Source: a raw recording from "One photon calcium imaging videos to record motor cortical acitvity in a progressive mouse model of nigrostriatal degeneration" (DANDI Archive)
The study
MitoPark mice gradually lose nigrostriatal dopamine neurons, a model of progressive parkinsonism. The authors image excitatory neurons of primary motor cortex (M1) repeatedly, at several ages, in MitoPark and control mice doing a reach-to-grasp task.

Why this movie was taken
It is one of many recordings in that series, not chosen for what it shows. This is control mouse ncb2065, 16-week age point, freely moving; reach times are not given. AAV-delivered CaMKII-GCaMP6f brightens as calcium rises when a neuron fires. The cells are listed as layer 5 corticospinal, seen from the side through a prism lens with a head-mounted one-photon microscope at 20 Hz. Left: fluorescence with out-of-focus glow; any blood vessels look dark. Right: same field, local dF/F minus its 25 px blur, which removes field-wide changes, zeroed at each pixel's 25th percentile, black -0.2% to white +3.1%; vessel edges can show with motion or width changes. The clip is a 0 to 59.45 s excerpt, 7 raw frames averaged per frame (about 0.35 s), so fast events blur. No motion or bleaching correction; scale not recorded; view may be rotated or mirrored.

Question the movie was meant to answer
What activity do M1 neurons show during a reaching session in a control mouse, for comparison across ages and with MitoPark mice?

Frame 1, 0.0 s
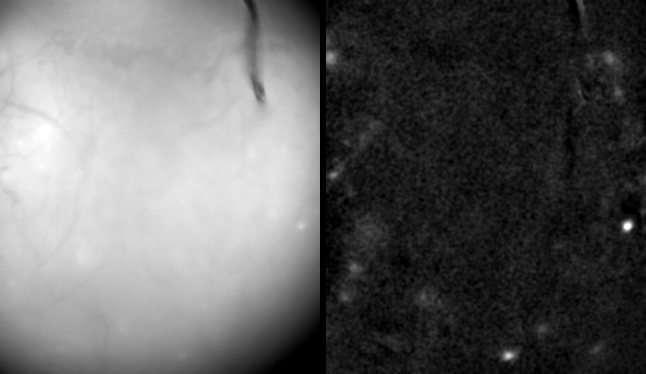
This is primary motor cortex of a healthy control mouse, where excitatory neurons carrying CaMKII-GCaMP6f, listed as layer 5 corticospinal cells, help drive the forelimb. Such neurons integrate cortical and thalamic input along their dendrites and send spikes to the spinal cord; each burst lets calcium in through voltage-gated channels, and GCaMP6f brightens within tens to hundreds of milliseconds, then fades over roughly a second or less as calcium is cleared. Midbrain dopamine tunes the basal ganglia loops feeding this cortex and also reaches M1 directly, so this animal's activity gives the dopamine-intact reference for MitoPark mice.

At this moment the population is sparsely active. Two compact, soma-like sources stand well above their own quiet levels, one of them visible even in raw fluorescence, and a handful of weaker ones are raised around the periphery, including a few beside the large vessel. Broader, hazier patches are probably cells or dendrites out of focus. The central tissue shows no distinct active cell, though its strong glow could hide small signals or reflect labelled neuropil. The large vessel is a blood-filled landmark; the paired edges along it suggest slight motion or width change rather than firing. Whether the mouse is reaching is unknown.

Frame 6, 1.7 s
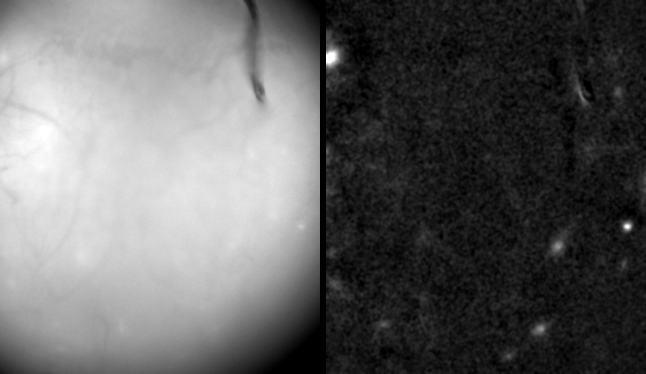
Activity is passing between individual neurons rather than rising across the whole population. The neuron at the field's edge, on the side opposite the large vessel, was only modestly active at first; its calcium climbs about threefold over 1.4 s and has only begun to fall at 1.7 s. GCaMP6f responds to a single brief burst faster than that, so this cell is probably firing repeatedly, with each spike adding calcium before the last is cleared.

Near the lower border, one of the two initially brightest cells declines while its weaker neighbour brightens at 1.4 s. By 1.7 s another neuron has switched on, with a faint extension that may be a proximal dendrite. The other initially bright cell dims only slowly, and the sources beside the vessel weaken. Such opposite changes in neighbours are hard to explain by shared motion, and suggest each cell receives different input. Hazier patches rise and fade around 1 s, probably out-of-focus cells or dendrites.

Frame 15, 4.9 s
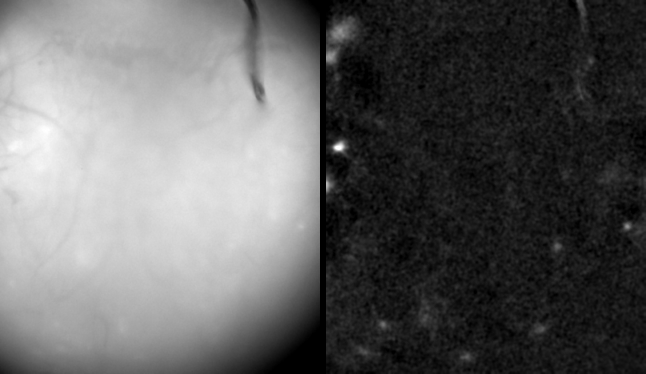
Activity is handed from one set of neurons to another: the early cells quiet down while different ones fire. The neuron with the faint extension peaks at about 2.1 s and then fades in steps to a weak signal. The sustained edge neuron and the isolated, initially bright cell also decline over 2 to 3 s. GCaMP6f clears faster than that after a single burst, so their firing probably tapers off rather than stopping abruptly.

Meanwhile, a second edge neuron strengthens by 4.2 s and weakens by 4.9 s. A compact cell among the fine vessels then switches on within 0.7 s, bright enough to stand out in raw fluorescence, which suggests a strong burst. Another cell near the lower border joins at 4.2 s. A faint elongated streak in the central tissue comes and goes, perhaps an out-of-focus dendrite.

Such staggered firing would suit neurons contributing to different moments of behaviour, but without reach times that link is a guess.

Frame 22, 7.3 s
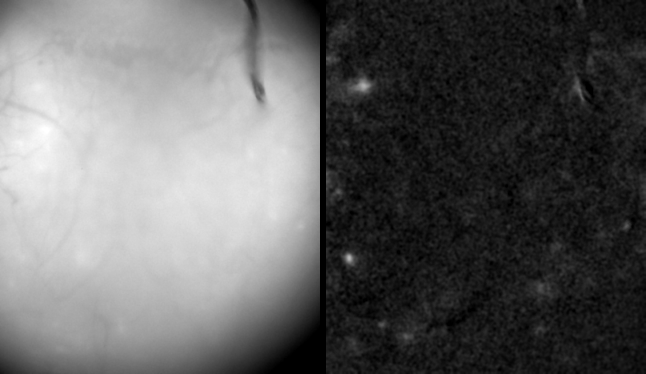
The neuron among the fine vessels stops firing or nearly so, and after a brief quiet spell different cells take over. Its signal drops steeply by 5.2 s, is weak by 5.6 s and is almost gone by 6.3 s. That is close to GCaMP6f's own decay as calcium is pumped out, which supports one short, strong burst rather than the tapering firing of earlier cells. Its neighbour at the field's edge fades over the same interval.

At 6.3 s few cells are distinctly active. The large vessel's edges become a bright-dark pair and fine vessels appear as arcs, so the tissue probably shifted slightly, perhaps as the mouse moved. The burst cell was already fading before this.

A compact neuron below the fine vessels then switches on at 6.6 s and peaks near 7.0 s. Another, above them, lights up within one frame at 7.3 s, with a hazy surround that is probably scattered light or nearby dendrites. Neither has the dark partner expected from motion, so both probably fired, about 0.7 s apart, continuing the sparse, staggered pattern.

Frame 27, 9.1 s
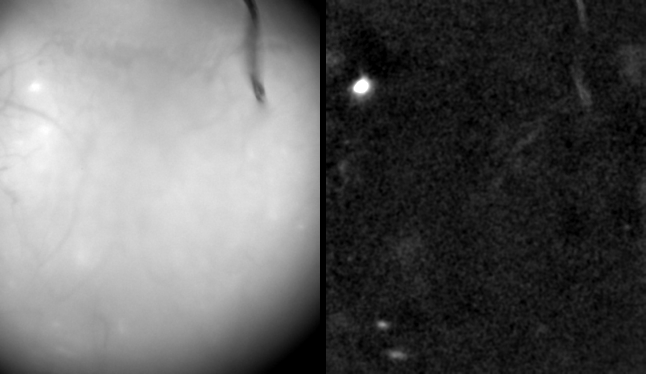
One neuron now dominates: the cell above the fine vessels that lit up at 7.3 s gains calcium steeply to about 8.0 s, then keeps rising slowly to 9.1 s, when its signal is near 6% and stands out clearly even in raw fluorescence. GCaMP6f should fade visibly within that second, so the cell is probably firing a sustained train. The processed view clips its peak, but raw fluorescence shows no pause in this period. The one-sided haze seen beside it at 7.3 s stays near 1% while the soma's signal triples, so it does not scale with the soma, which fits a separate out-of-focus cell or process better than light scattered from this soma. The dark zone around it is probably from the blur subtraction, not inhibited neighbours.

The compact cell below the fine vessels decays to near baseline by about 8.4 s, as after a brief burst. At the lower border, one neuron is most active around 7.7 to 8.0 s, then fades as two neighbours strengthen by 8.7 s and remain active. Strong, prolonged firing in one cell thus does not recruit the visible population.

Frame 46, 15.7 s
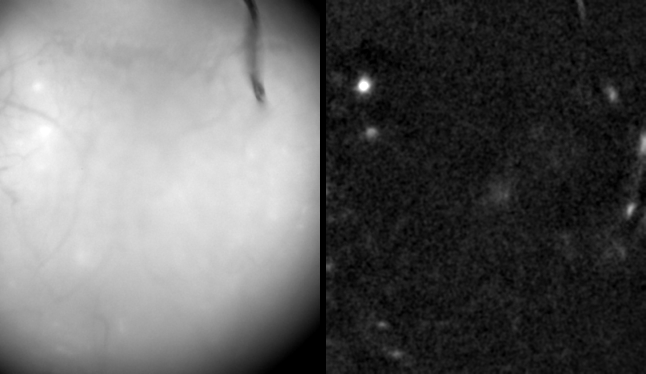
The dominant neuron above the fine vessels ends its long activity, then fires again, so the same cell is recruited twice within about 7 s. Its calcium stays high until about 11.2 s, falls by 12.6 s and is weak at 13.6 s. It rebounds from 14.0 s, about tripling within 0.7 s, and is still strong at 15.7 s, while its soma stays in place, which makes lateral motion an unlikely cause; a focus change is harder to exclude. Firing probably slowed and then resumed, perhaps with renewed synaptic input, since a simple GCaMP6f decay could not rebound.

A source at the nearby field edge does the opposite, standing out at 13.6 s as the dominant cell dims, then weakening. By 15.7 s a cell just below the dominant one is moderately active.

Beyond the large vessel, one edge source is bright at 10.1 s and others are active by 15.7 s. The faint streak joining two of them may be a dendrite. A soft source in the central tissue builds from about 10 s and persists, probably an out-of-focus cell.

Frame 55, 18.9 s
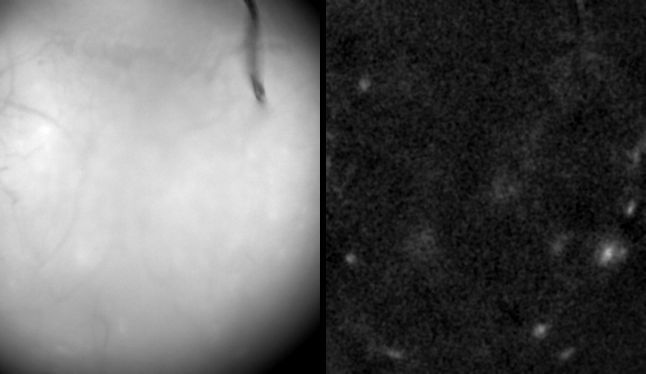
Activity moves away from the twice-recruited neuron and toward cells on the large-vessel side and along the lower border. The neuron's second active period ends gradually: its calcium is still high at 16.1 s, clearly lower by 17.5 s and weak from 18.2 s. This is slower than GCaMP6f clearing after one burst, so its firing probably tapered off.

Beyond the large vessel, one edge source fades by 17.5 s while the compact cell below it peaks near 16.8 s, then declines. The streak between them dims with the upper source even as the lower cell peaks, so if it is a dendrite, it probably belongs to the upper source. Next, a broader neuron gains calcium over about 2 s and is still bright at 18.9 s, suggesting repeated firing; its halo suggests a soma slightly out of focus. Its neighbour rises only briefly, peaking near 18.2 s, so adjacent cells still follow separate time courses.

At the lower border, several cells are active at 16.8 s and two remain detectable afterwards, continuing the sparse, staggered pattern.

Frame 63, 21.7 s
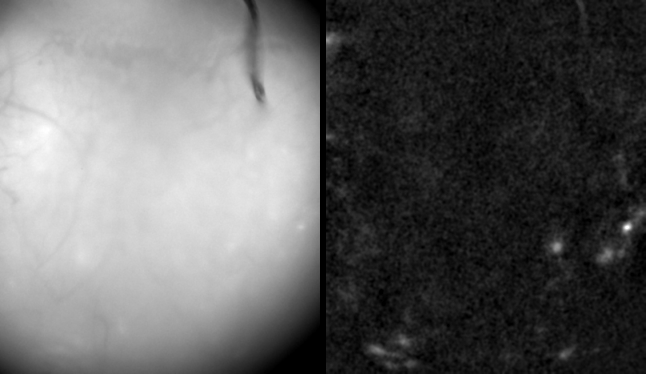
Activity now passes through a local group of neurons beyond the large vessel, each with its own time course. The neighbour of the broad neuron, weak at 19.2 s, gains calcium by 19.9 s, is strongest around 20.3 to 20.6 s, then declines. Vessel-edge signals at 19.9 and 20.3 s indicate a small tissue shift or width change, but the cell stays bright after they subside, so it probably fired a short train. It sits where the neuron with the faint extension fired near 2.1 s, and an extension appears again, so this is probably the same cell with a proximal dendrite or a constant overlapping neighbour.

The broad neuron resolves into two adjacent sources by 19.9 s, so its earlier halo was probably partly a second cell rather than defocus alone. Both weaken by 21.7 s.

Near the field edge, a compact neuron just below the one that is fading gains calcium from about 19.3 s and dominates by 21.7 s, visible even in raw fluorescence, which suggests continued firing. Its position is that of the isolated cell that was brightest at the start, recruited again after a long silence. Along the lower border, one cell fades while a separate cluster becomes active. Overlapping activity here could reflect shared input, but the offset peaks argue against a synchronous population burst.

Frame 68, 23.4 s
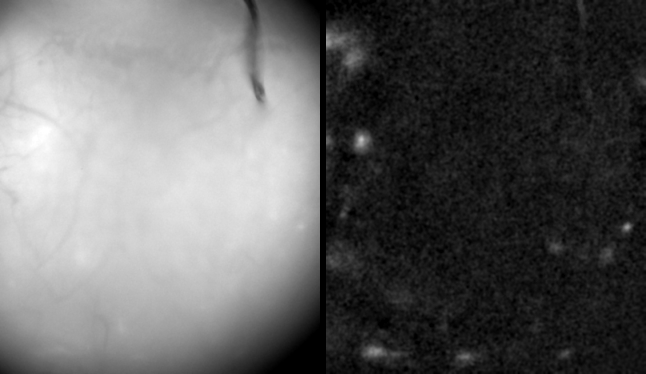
Activity shifts back across the field: the group beyond the large vessel winds down while a compact neuron among the fine vessels fires. That neuron is barely detectable at 22.0 s, clear by 22.4 s and strongest around 22.7 to 23.1 s, then begins to dim. A rise over about 0.7 s is slower than GCaMP6f's response to a single spike, so it probably fired a short burst or train. It lies about two soma widths from the cell that burst near 4.9 s while the vessels have hardly moved, so it is a different neuron of the same small neighbourhood.

Beyond the large vessel, the dominant edge neuron and its companions dim gradually over more than a second but remain detectable, so their firing probably tapers off at different rates.

By 23.4 s, a hazier source above the fine vessels is brightening, and another appears along the lower border. Their near-coincident onsets could reflect shared input, but one pairing cannot show it.

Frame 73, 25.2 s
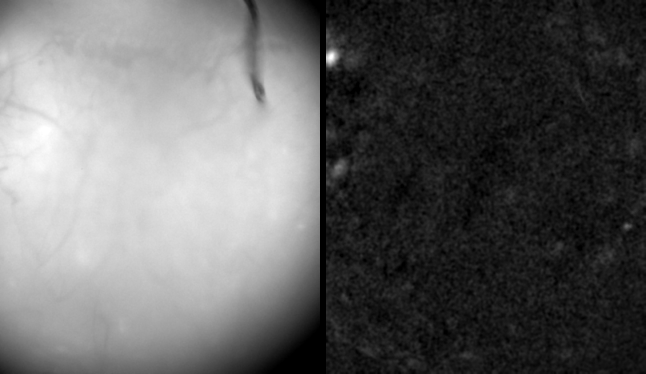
Most of the active neurons fall quiet within about a second, leaving one edge neuron dominant. The burst cell among the fine vessels is already dimmer at 23.8 s, weak at 24.1 s and almost gone by 24.8 s, close to GCaMP6f's own clearance, so its firing probably stopped around 23.4 s. The hazier source above it peaks at 23.8 s and fades as its neighbour at the field edge appears at 24.1 s, brightens steeply and stays bright at 25.2 s, probably through repeated firing. This edge neuron sits exactly where the sustained edge cell fired in the first seconds, so it is probably that cell, recruited again after about 20 s.

Along the lower border and beyond the large vessel, most sources become faint by 24.8 s, including one briefly active at 23.8 to 24.1 s. The vessel's signal also changes, so a slight focus shift may exaggerate this shared dimming, though it would not easily explain the edge cell's rise.

A source below the burst cell has a dark partner at 24.1 s, suggesting motion; a source slightly lower at 25.2 s has no clear one and could be firing.

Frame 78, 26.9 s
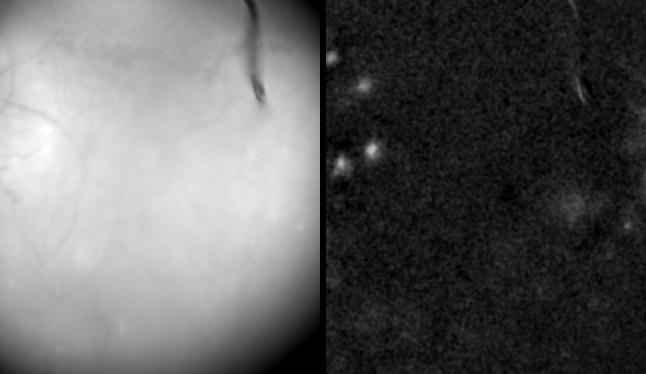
Activity builds again near the fine vessels, with neighbouring neurons firing in succession. The source below the earlier burst cell, ambiguous at 25.2 s, brightens by 25.5 s and stays strong to 26.2 s, which now favours real, probably repeated, firing over motion. As it starts to dim, a compact neuron among the fine vessels switches on at 26.2 s, peaks near 26.6 s and remains bright. It lies more than one soma width from the cell that burst near 22.7 s, in tissue that has barely moved, so it is another member of this local group rather than the same cell firing twice.

At 26.9 s the lower source changes shape and its brightest point shifts while the compact neuron stays put, so a second overlapping cell may have joined. A neuron above the fine vessels also appears within one frame, probably starting a burst; its position matches the cell that dominated from 7.3 s. The edge cell that dominated at 25.2 s declines gradually, as if its firing tapers.

On the large-vessel side, a broad haze strengthens from 25.9 s, probably out-of-focus cells or dendrites, though the vessel's edge signal also changes, so a small focus shift could contribute.

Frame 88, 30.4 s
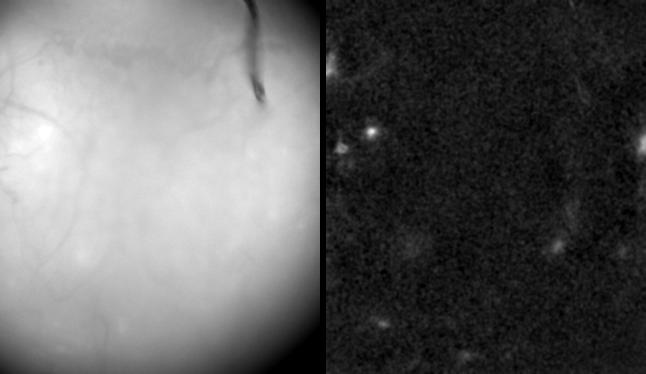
The neurons near the fine vessels wind down together, the visible population stays quiet for about a second, and then a new set fires. The compact neuron and the one above it are dimmer by 27.6 s, and the compact one is faint by 28.7 s, so their firing probably stopped or tapered off. The edge cell stays bright to 28.0 s and never fully fades, so its decline was not the end of its activity.

The haze on the large-vessel side peaks at 27.6 to 28.0 s, when the vessel's edge signal is weak. This favours a real out-of-focus calcium rise over the focus shift considered earlier. The vessel signal strengthens only at 29.4 s, after most cells have dimmed.

By 30.4 s two adjacent neurons glow just above the earlier pair. The vessels have not moved that far, so they are different cells from that pair. The one farther from the field edge sits where a moderately active cell fired at 15.7 s, and the other lies close to the brief burst of 4.9 s, so both are probably being recruited again. Neurons beyond the large vessel and along the lower border are active too, perhaps reflecting shared input.

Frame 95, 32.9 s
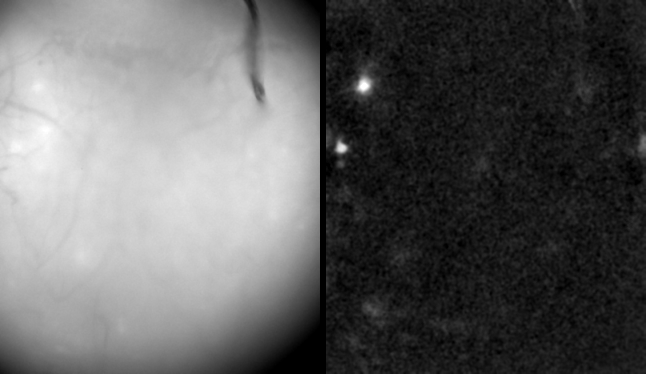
Activity is handed between the two adjacent neurons near the fine vessels, and then a third fires strongly above them. The initially brighter neuron fades from 30.4 s and is barely detectable by 31.5 s, close to GCaMP6f's own clearance, so its firing probably stopped. Its neighbour, nearer the field edge, brightens sharply by 30.8 s and stays high to 31.5 s, probably through repeated firing. It dims by 32.2 s and partly recovers at 32.9 s, suggesting renewed spikes. A source just below it is distinct at 32.2 s, then weakens.

Hazy signal above this group precedes the third neuron. A faint focus appears within it at 32.5 s, and by 32.9 s the soma is bright even in raw fluorescence, suggesting a strong burst. Its position suggests the cell that dominated from 7.3 s and again near 15 s.

Beyond the large vessel, the compact neuron fades while the edge source persists longer; lower-border cells rise only weakly. These separate courses again argue against a synchronous population burst.

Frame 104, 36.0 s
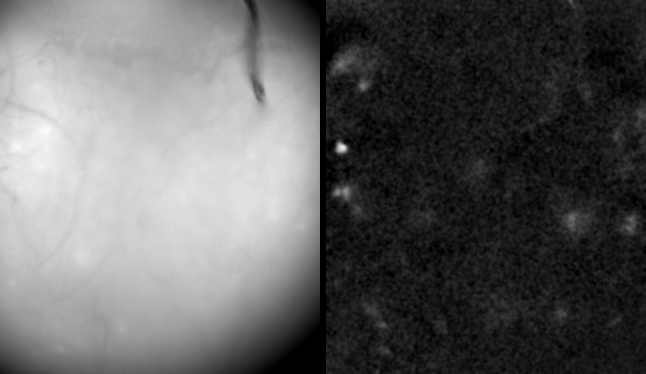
The edge neuron near the fine vessels takes over from its neighbour above and fires persistently. Its partial recovery at 32.9 s was the start of a stronger active period: its calcium reaches the display limit by 33.6 s, stands out in raw fluorescence and stays high to 35.0 s, which supports renewed spikes. It is dimmer but still active by 35.7 s.

The neuron above fades over 2 to 3 s, slower than GCaMP6f clearance alone, so its firing probably tapered off. A hazy extension seen beside it from 33.6 to 34.3 s may be a dendrite, but by 35.7 s the haze lies broadly toward the field edge, more like separate out-of-focus cells.

As these two weaken, other neurons join. Two sources beyond the large vessel build from about 35.0 s, and a close-set pair of foci below the edge neuron appears by 35.7 s and strengthens. The edge neuron's soma stays in place, so lateral motion is an unlikely cause. Their nearby onsets could reflect shared input, while the lower-border cells are already fading.

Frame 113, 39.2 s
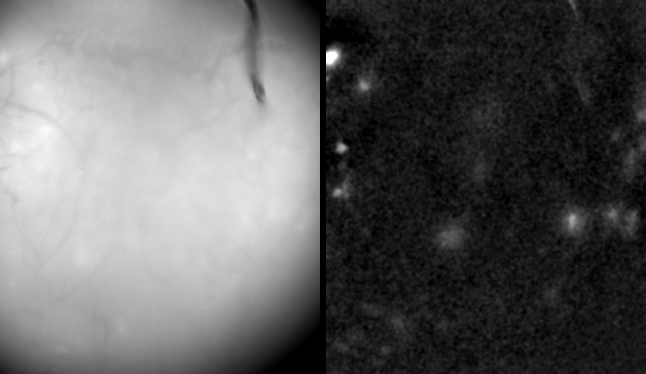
A neuron at the field edge above the fine vessels becomes the most active cell, while a smaller one below fires only briefly. The upper cell appears by 37.8 s, reaches the display limit by 38.5 s and is still gaining calcium at 39.2 s, when it nears 5% and is also visible in raw fluorescence, so it is probably firing a train. Its position matches the edge cell that led in the first seconds and again near 25 s, which makes this probably its third recruitment. This time its neighbour above the fine vessels is active alongside it, so the two can fire together.

The earlier edge neuron dims by 37.1 s but does not go silent. A source just below it peaks near 38.1 s and is almost gone by 39.2 s, as after one short burst.

In the central tissue, a broad, soft source builds from 37.1 s, probably an out-of-focus neuron firing repeatedly; it lies well away from the soft source of 10 to 19 s, so it is a different one. Beyond the large vessel, one edge source is active only around 36.4 to 37.1 s, while the compact neuron below persists and strengthens.

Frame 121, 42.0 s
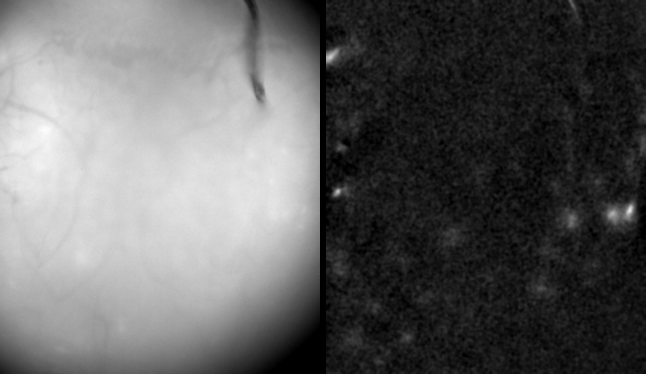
Activity moves from the upper field edge to a neighbouring pair of neurons beyond the large vessel. The dominant edge cell loses calcium over more than 2 s but remains active at 42.0 s. That is slower than GCaMP6f clearance alone, so its firing probably tapers off. Its remaining signal becomes oblique, which could be a proximal dendrite or an overlapping cell. Its neighbour above the fine vessels fades sooner, and the soft central source declines gradually, as expected if that out-of-focus neuron's train is ending.

Beyond the large vessel, the compact neuron dims while one of the pair, already rising slowly, reaches its peak at 41.3 to 41.6 s. The other, nearer the field edge, starts only at about 40.6 s and overtakes it by 42.0 s, so even adjacent cells start separately. This edge cell sits where the compact neuron peaked near 16.8 s, so it is probably the same cell firing again.

Among the fine vessels, the edge neuron and the foci below it dim at 40.2 to 40.6 s and partly recover by 40.9 s. This could be renewed, shared input, but a brief focus change could also do it.

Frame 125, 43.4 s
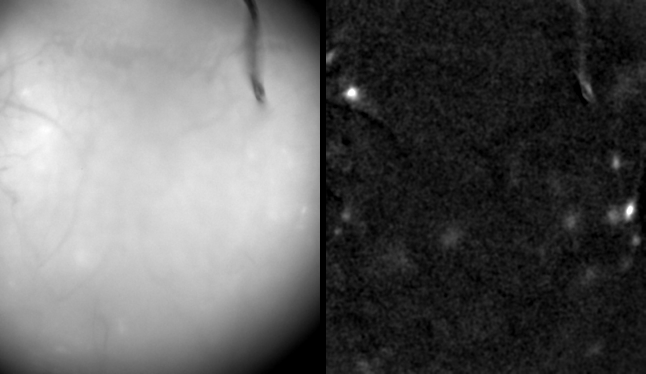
A second neuron above the fine vessels starts a strong burst while one cell beyond the large vessel takes over from its partner. The upper neuron is barely present at 42.7 s. A small focus appears within haze at 43.0 s, and by 43.4 s the soma reaches the display limit and shows in raw fluorescence, much like the onset near 32.9 s. It lies just over one soma width from the cell that dominated earlier, and the tissue has shifted far less than that, so it is an adjacent neuron, and the earlier cell stays silent. The dark arc beside it follows a fine vessel and, with the large vessel's stronger edges, suggests a slight shift or width change, but this is unlikely to produce such a compact, bright soma.

Beyond the large vessel, the pair's edge cell brightens to the display limit while its partner dims, so their firing diverges. A neuron above them joins at 42.7 to 43.0 s. Among the fine vessels, the edge neuron fades over about a second as a focus below it briefly strengthens.

The soft central source strengthens again, peaking near 42.7 s, so its earlier decline was probably only a pause.

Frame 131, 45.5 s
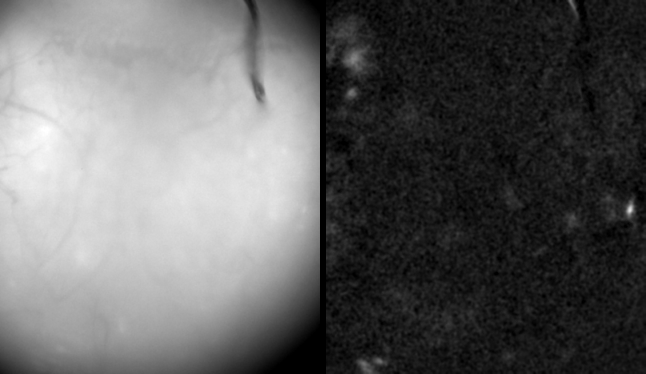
The burst of the second upper neuron ends quickly, and a hazier source just above it takes over. The neuron's calcium peaks near 43.7 s, drops by about half by 44.4 s and is weak by 45.5 s, when its soma no longer stands out in raw fluorescence. The initial fall is close to GCaMP6f clearance, but the remaining tail suggests a few later spikes. This recruitment is briefer than the sustained one its neighbour showed from 7.3 s, so adjacent neurons here differ in how long they fire as well as when.

The haze is faint at 44.8 s and strong by 45.1 s. Its soft outline suggests out-of-focus cells or dendrites, while the still-compact soma below argues against general defocus.

Beyond the large vessel, the edge cell declines only slowly and remains active, probably still firing, whereas the neuron above it is nearly gone by 44.4 s. The soft central source also fades. At the lower border, one source becomes active at 44.1 s and a second focus separates from it by 45.1 s, probably a neighbouring cell joining.

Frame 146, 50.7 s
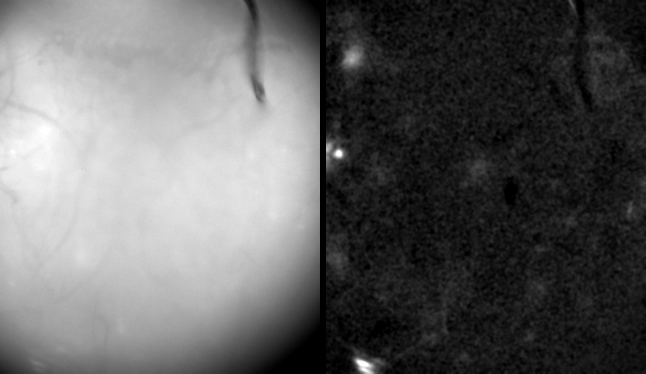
A neuron at the lower border becomes the longest-active cell of this interval, while a compact neuron among the fine vessels fires in separate bouts. The border neuron dims at 46.2 s, is bright by 47.2 s, and is strong in every later view to 50.7 s. GCaMP6f could not hold that level without further calcium entry, so the cell is probably firing repeatedly. A neighbour farther along the border is distinct only around 48.3 s.

Near the fine vessels, a hazy source at 47.2 s fades before a compact soma appears at 49.0 s. The soma weakens at 49.7 s, then reaches the display limit by 50.7 s, visible in raw fluorescence, suggesting renewed, stronger spiking. The haze above fades by 46.2 s and returns more sharply at 50.7 s, so it probably includes a cell near focus.

Beyond the large vessel, the long-active edge cell finally winds down. A soft central source builds from 49.0 s, well apart from the one that faded near 44 s, so it is a different source, active earlier around 34 to 39 s. The dark spot beside it creeps about one soma width between 48.6 and 50.7 s. Such movement suggests blood cells passing slowly along a capillary, though this is a guess, and it is not evidence of inhibition.

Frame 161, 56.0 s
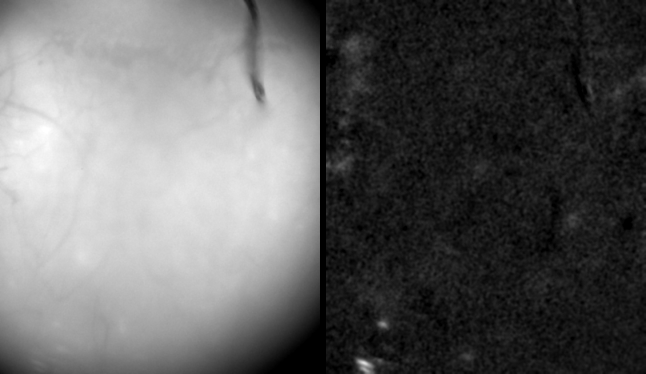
The population settles into a quieter state, with one long-active group at the lower border and brief, weak firing elsewhere. Among the fine vessels, the compact neuron that was bright at 50.7 s is nearly gone by 51.8 s, close to GCaMP6f clearance, so its firing probably stopped soon after 50.7 s. It then rises twice more, peaking near 52.8 and 54.9 s at about half its earlier height, so it is firing in short, repeated bouts about 2 s apart. A neighbour just above is bright by 51.8 s and weaker by 52.5 s. Both are visible at 52.5 s, so they are separate cells rather than one displaced soma.

The haze above shifts its brightest point within about a second of 50.7 s, as if a second out-of-focus cell joins, then fades over several seconds, while another patch emerges below it by 55.3 s. The soft central source strengthens at 51.8 s, then declines.

The border signal persists to 56.0 s, though dimmer. Its parallel streaks suggest overlapping cells or processes, so the earlier single-neuron reading is uncertain, and slow focus drift could contribute. A separate compact neuron nearby, faint at 55.3 s, strengthens by 56.0 s, probably beginning a burst.

